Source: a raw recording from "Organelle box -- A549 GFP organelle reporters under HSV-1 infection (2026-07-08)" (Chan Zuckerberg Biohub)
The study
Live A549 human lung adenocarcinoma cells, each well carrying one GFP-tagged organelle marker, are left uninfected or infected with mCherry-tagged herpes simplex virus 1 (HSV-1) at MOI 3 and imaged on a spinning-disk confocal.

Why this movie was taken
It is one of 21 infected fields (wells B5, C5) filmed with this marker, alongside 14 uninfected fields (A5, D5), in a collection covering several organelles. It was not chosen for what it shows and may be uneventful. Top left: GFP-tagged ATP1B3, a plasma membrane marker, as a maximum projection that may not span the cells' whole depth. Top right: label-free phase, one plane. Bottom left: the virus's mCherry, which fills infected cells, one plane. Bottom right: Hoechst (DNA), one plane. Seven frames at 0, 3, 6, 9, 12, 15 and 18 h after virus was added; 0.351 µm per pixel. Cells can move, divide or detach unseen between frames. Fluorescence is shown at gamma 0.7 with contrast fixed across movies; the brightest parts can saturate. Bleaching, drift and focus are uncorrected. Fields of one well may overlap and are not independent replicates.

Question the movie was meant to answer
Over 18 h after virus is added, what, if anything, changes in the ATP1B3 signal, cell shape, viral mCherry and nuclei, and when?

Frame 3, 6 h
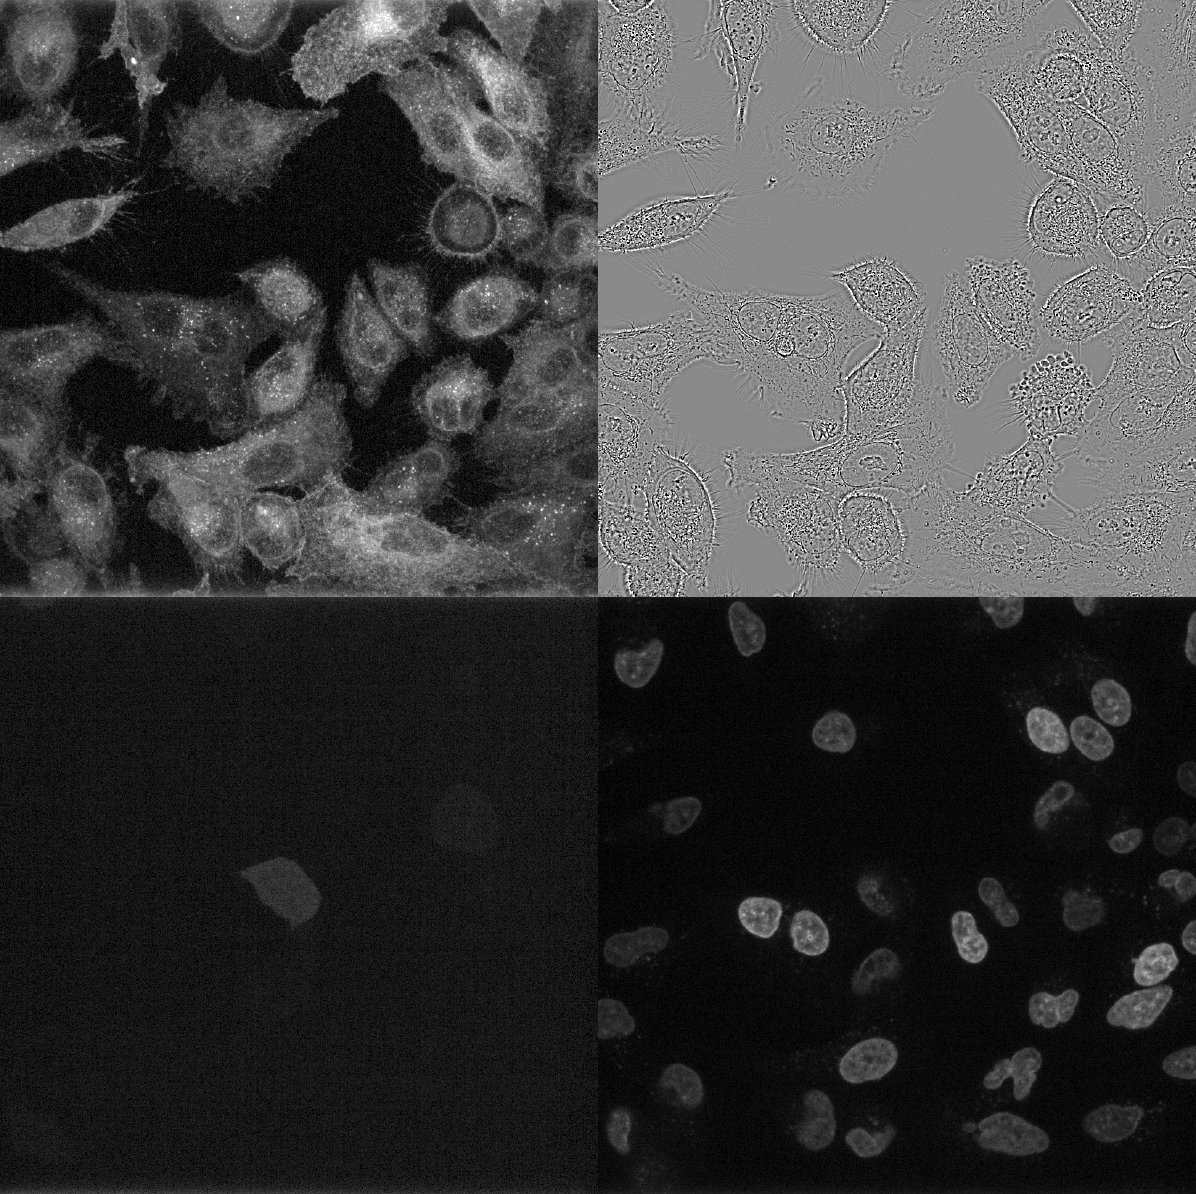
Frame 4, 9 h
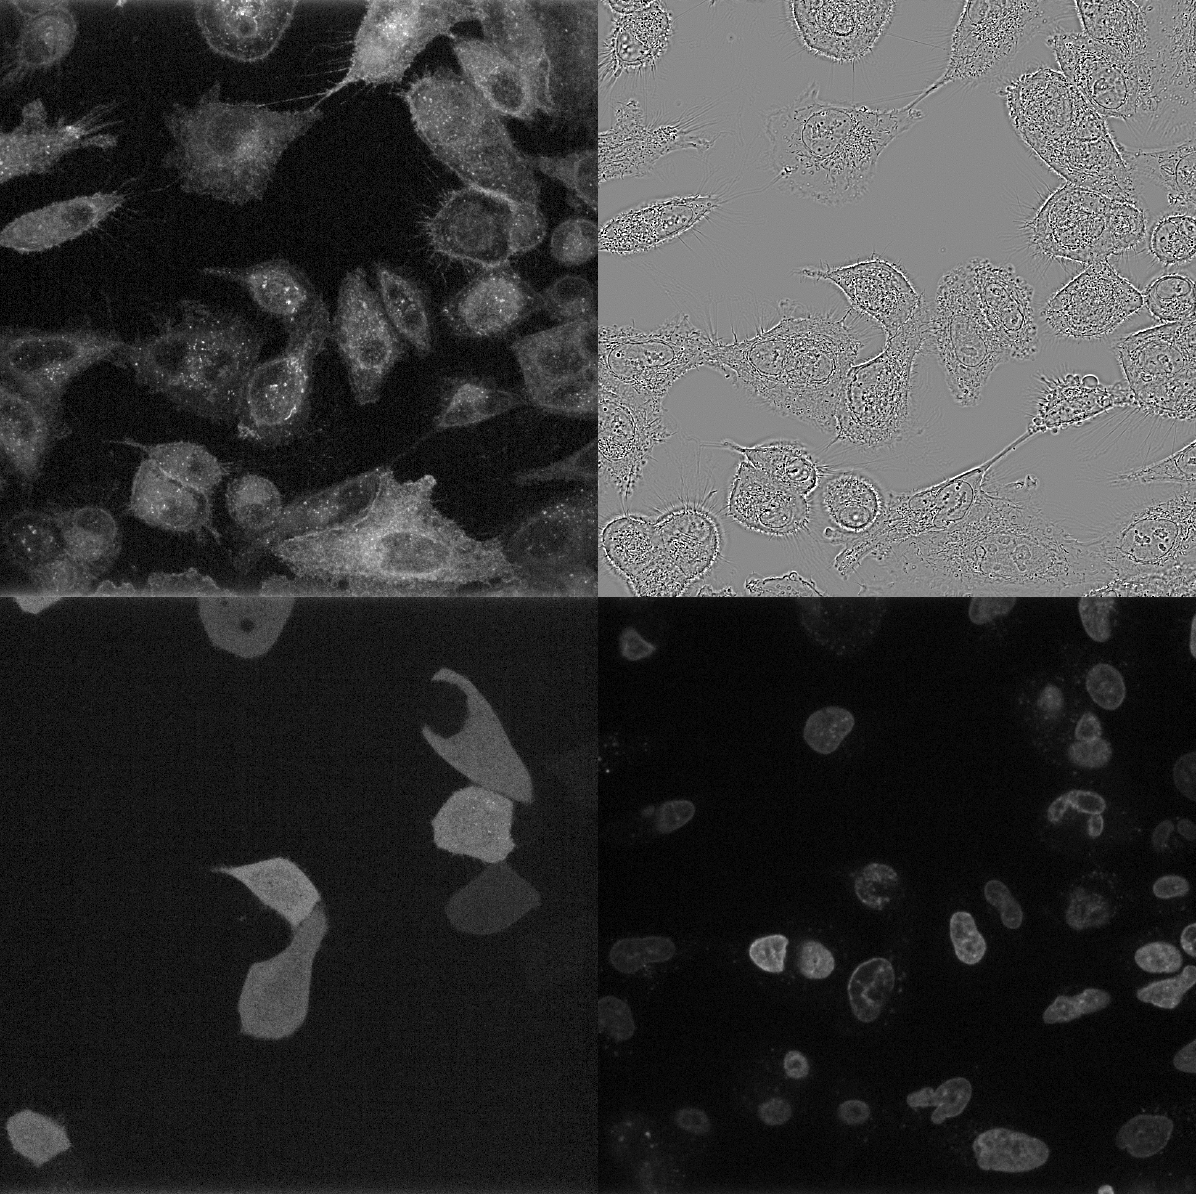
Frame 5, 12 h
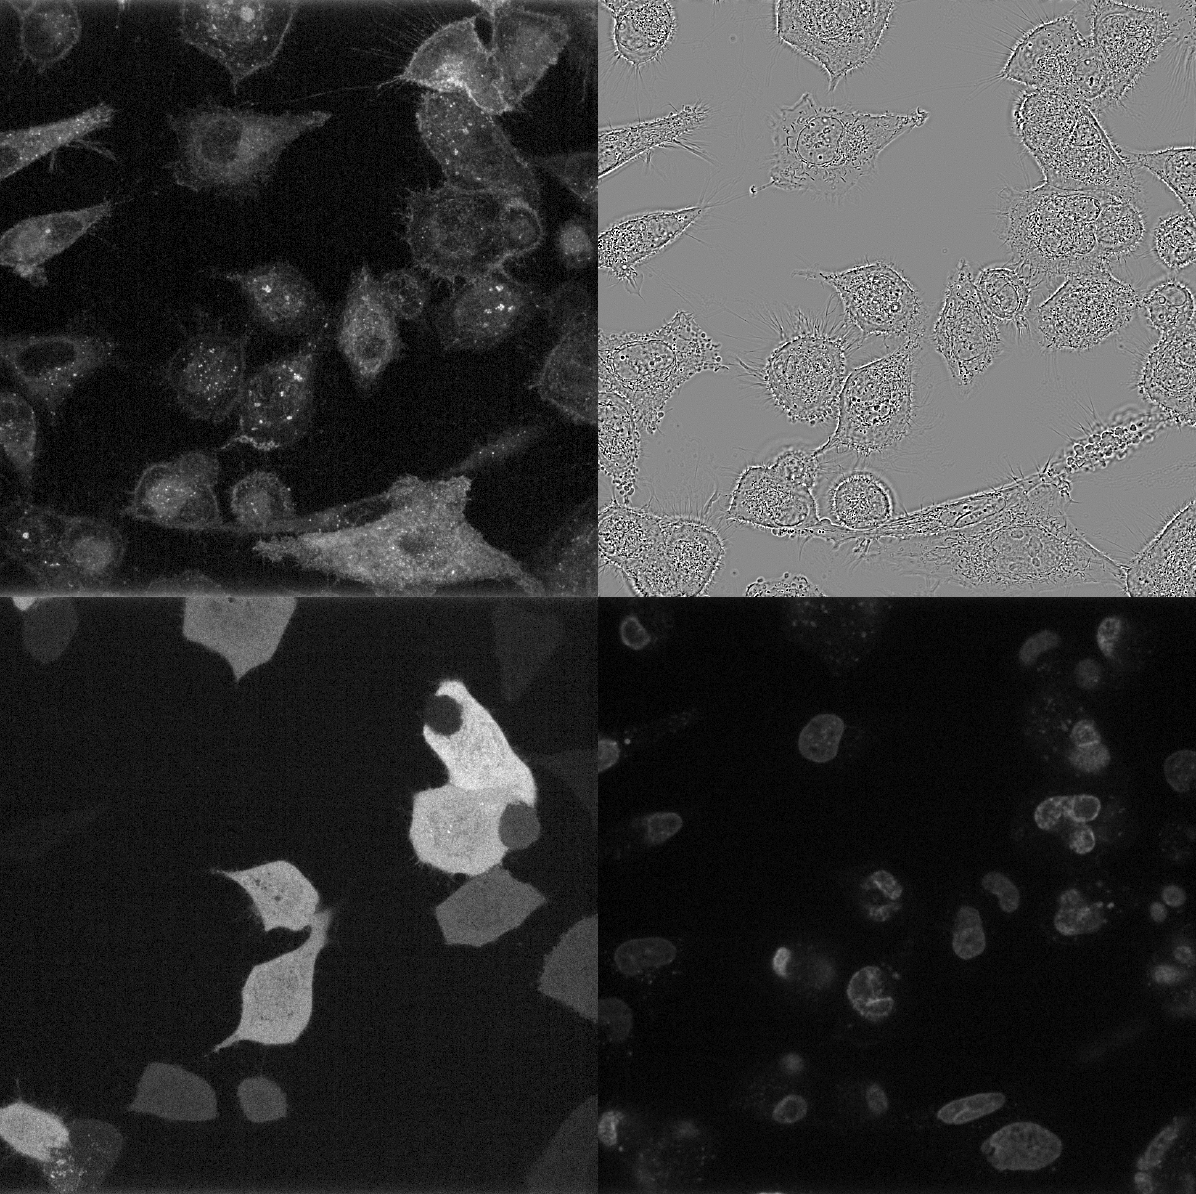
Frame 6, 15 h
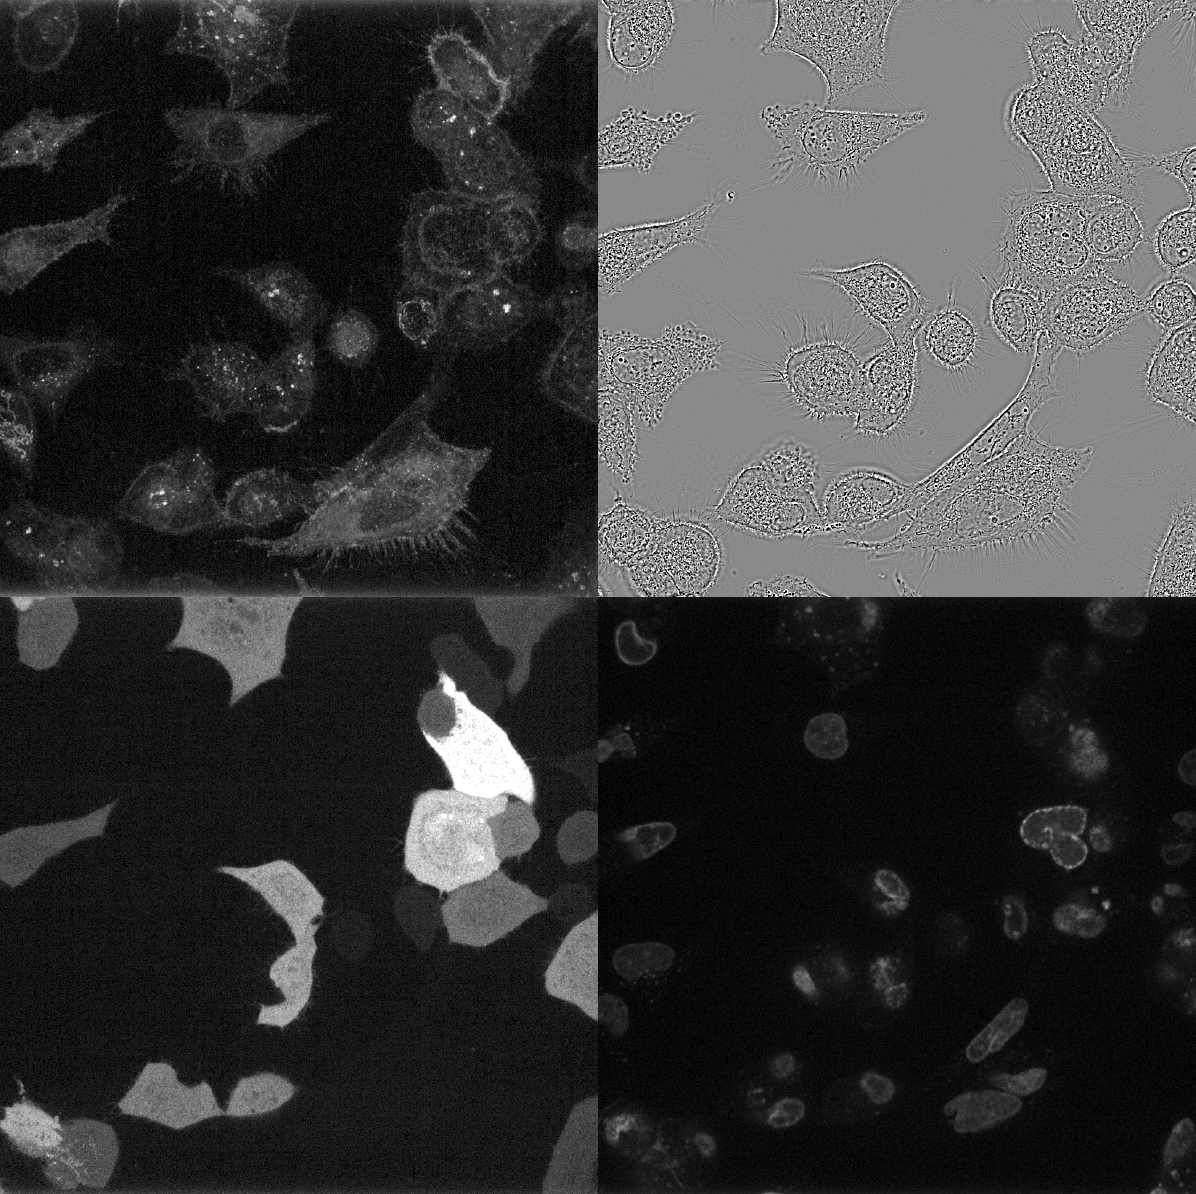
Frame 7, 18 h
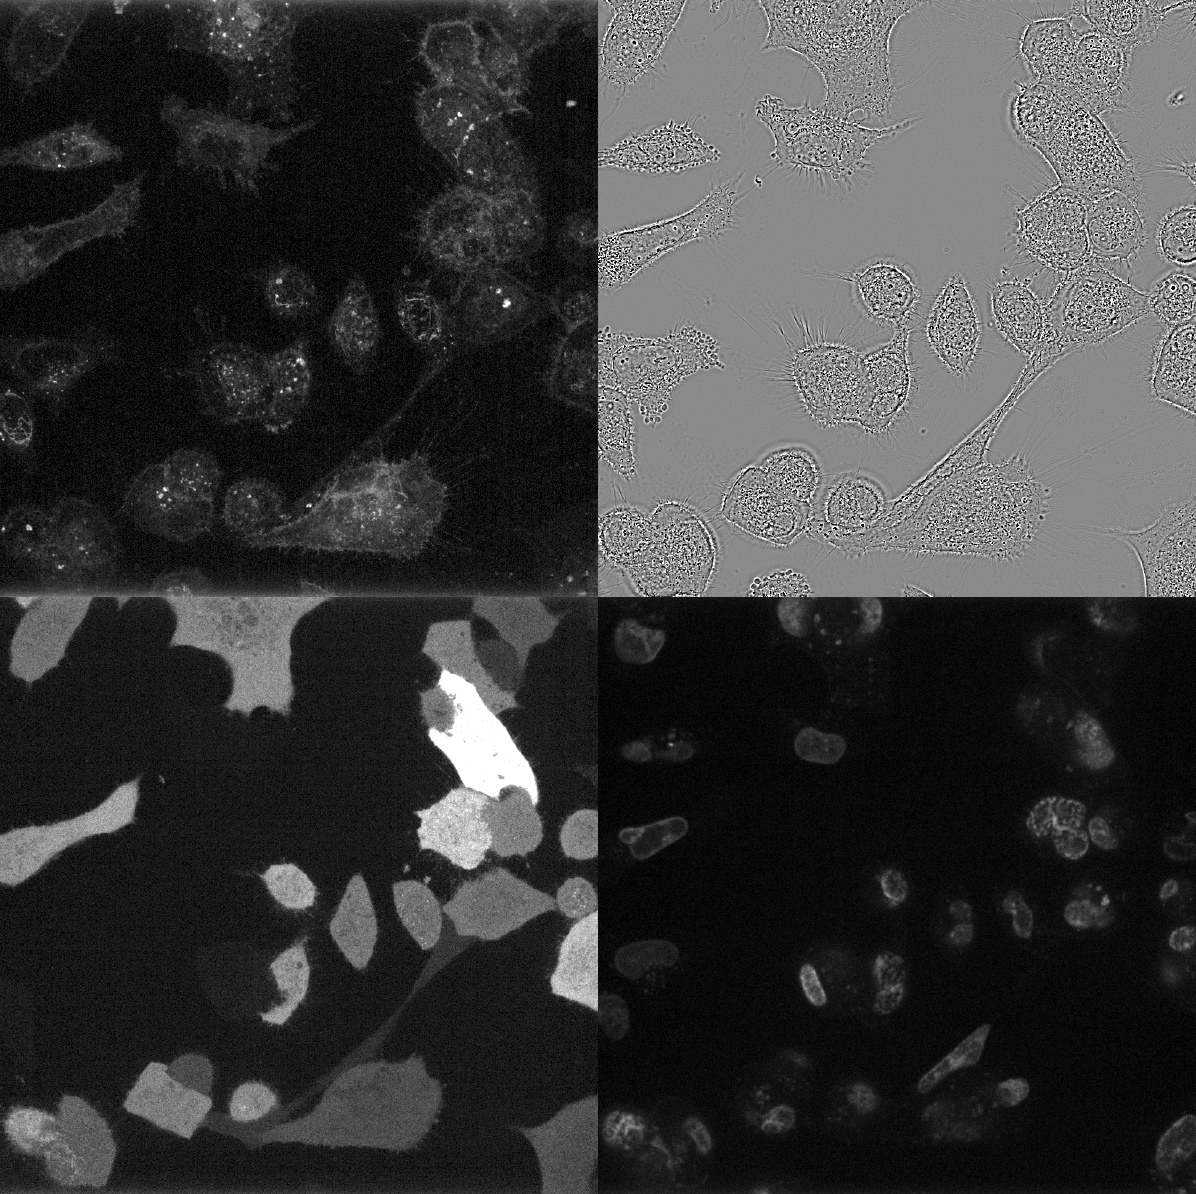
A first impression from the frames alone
A hold-out cell keeps its pump and spread shape until 12 h, then retracts on a comb of fibres by 15 h, one frame before its mCherry appears. Seen: when most neighbours have rounded and dimmed, this cell is still broad, with widespread ATP1B3 and no clear mCherry at 12 h. At 15 h it has drawn back, leaving closely spaced ATP1B3-lined retraction fibres along one side, still without mCherry. At 18 h mCherry is clear and ATP1B3 lies in strands and puncta. It repeats the field's sequence with a delay of many hours, so contraction and pump redistribution seem timed to the cell's own infection rather than to the medium or to light exposure. The cause of the delay is inference: late secondary infection, a slow genome, or resistance linked to large size.

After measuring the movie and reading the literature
Late-infected cell stays spread, then retracts
One cell in a herpes-infected field kept its spread shape and membrane pump signal longer than most neighbours and drew back in the same three-hour interval in which faint viral colour probably first appeared, but most of the infected cells counted had dimmed before showing any viral colour.

What is seen is one cell. A broad cell at the bottom keeps its pump signal and spread form while most neighbours dim and round. Between 12 and 15 h its GFP falls 30% and it draws back, leaving retraction fibres about 4 µm apart; at 18 h GFP lies in spots and strands. The area loss is 34% from 12 h but only 18% from 9 h, and the 12 h outline probably includes part of a neighbour.

One timing detail is probably wrong. At 15 h the cell is 3.58 grey levels above reference in the mCherry panel, where 66 same-shaped empty placements never exceed 1.93. Smaller excesses at 9 and 12 h weaken this, but the 15 h excess is much the largest while GFP is falling. Retraction and probable viral expression share one interval; their order is not shown.

Does the cell stand for a rule? The reader's own refuter came out against it in the cells I could follow. In 43 tracked infected cells, perinuclear GFP and local cell cover follow time since virus, and mCherry onset adds nothing significant (p about 0.2), while mCherry itself validates the test. At 9 h, 54 of 74 mCherry-negative nuclei are already below the control tenth percentile. Late in the movie the ring measure partly reflects shrinkage, but at 9 h cover is still 0.92-0.98.

There is nevertheless a late minority. At 12 h, 13 of the 14 brightest nuclei are mCherry-negative, against 40 of 78 of the rest (p=0.003), in all four infected fields. The cut was chosen afterwards, one of the 13 is contaminated by this very cell, and the difference is absent at 9 and 18 h. Tracking kept only 4 of these 14, so it describes the majority and not them. Retention does not correlate with onset among tracked cells (p=0.48). One of three other infected movies has a close match, by eye, without the comb.

Medium or light alone is unlikely: both controls keep 75-82% of their GFP and fill in. Size as resistance is unlikely: a large C5_7 cell is positive at 6 h and stays spread. Combs also occur early in infection and in a control.

Untested: whether this cell was infected late or progressed slowly, and why others dim early; host shutoff is only a lead. Nearest in print is PMC7948757, which already reports asynchronous stages and rounding with late mCherry. Only the ATP1B3 timing is left as new, and modestly so. The record has no paper.

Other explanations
For this one cell, cause untested:
- Slow primary infection or low dose, about 55%. For: partial dimming by 12 h. Against: no entry marker.
- Late secondary infection, about 30%. For: neighbours are mCherry-positive from 6-9 h. Against: same lack of a marker.
- Large size gives resistance, about 5%. Against: early nuclear area does not predict onset (Spearman -0.09, p=0.66); the large C5_7 cell is among the first positive.
- Other or unknown, about 10%.

Alternative readings of the observation (separate from the above):
- Medium or light alone, about 5%. Controls end at 75-82% of initial GFP with cover 0.95-0.96; the four infected fields at 20-27% (mCherry-positive nuclei) and cover 0.24-0.31. Not excluded: bleaching unmasked when synthesis stops.
- Migration with trailing-edge retraction, about 20% for the comb. Fibres are seen by eye in infected cells at 3-6 h (B5_8) and in one control at 0 h.
- Imaging geometry, about 15% for part of the dimming. The projection may not span thick rounded cells; a 12-pixel ring takes in bare substrate once cells shrink (cover of the larger 35-pixel disk 0.63-0.67 at 15 h, but 0.92-0.98 at 9 h), so late ring GFP is partly shape. It cannot easily explain 9 h dimming. mCherry and Hoechst are single planes, so a thin cell's onset or a nuclear area could be misjudged. Gamma was inverted and saturation in this cell is at most 0.01%.

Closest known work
NEAREST: PMC7948757 (opened in passages), dual ICP0/gC reporter HSV-1. Same: large cell-to-cell variation in stage; cells usually begin to round when late-gene mCherry appears, then show thin protrusions. Differs: no ATP1B3; has the immediate-early marker missing here. What is left as new is only the ATP1B3 timing.
- PMC5671993 (passages): mCherry HSV-1 in Vero, MOI 5; onset differs by more than 3 h between cells. No host membrane marker.
- PMC5676043 (passages): 400 YFP-tagged host proteins tracked in HSV-1 infection, 4 responded. Passages returned do not mention ATP1B3; supplements not seen.
- PMC10374626 (passages): cell size does not correlate with viral gene expression; some late cells with an early state attributed to secondary infection.
- PMC7539533 (passages): surface remodelling by pUL56/GOPC; no ATP1B passage returned; tables not seen.
- PMC3838292 (passages): vhs depletes the membrane protein tetherin via its mRNA; a mechanism lead only.
- PMC7925104 (opening only, not opened): vhs acts after entry.

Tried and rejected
- 'One frame before its mCherry': not supported; probable faint mCherry at 15 h, with the weaker 9 and 12 h excesses reported.
- 'Timed to own infection' as a general rule: not supported in 43 tracked cells; a late bright minority favours it. mCherry onset is not the time of infection, so neither result dates infection itself.
- 12 h/6 h retention against onset, 41 tracked cells: Spearman 0.11, p=0.48; against the hold-out idea.
- Onset thresholds 3, 5, 10: ring GFP p=0.47, 0.20, 0.18; cover 0.26, 0.19, 0.10; nuclear area 0.02, <0.005, <0.005; relative graininess 0.025, 0.005, <0.005; Hoechst intensity 0.035, 0.02, 0.05; absolute spot fraction 0.50, 0.10, 0.39, no effect. Relative graininess is divided by local GFP, so dimming can raise it.
- Initial GFP against onset: p=0.19, 0.017, 0.059 by threshold; not claimed.
- Elongated neighbour as counter-example: ring GFP 0.168 (9 h), 0.192 (12 h, contaminated by the hold-out), 0.074 (15 h) before mCherry +14 at 18 h. Identity across frames is inferred, so it is weak.

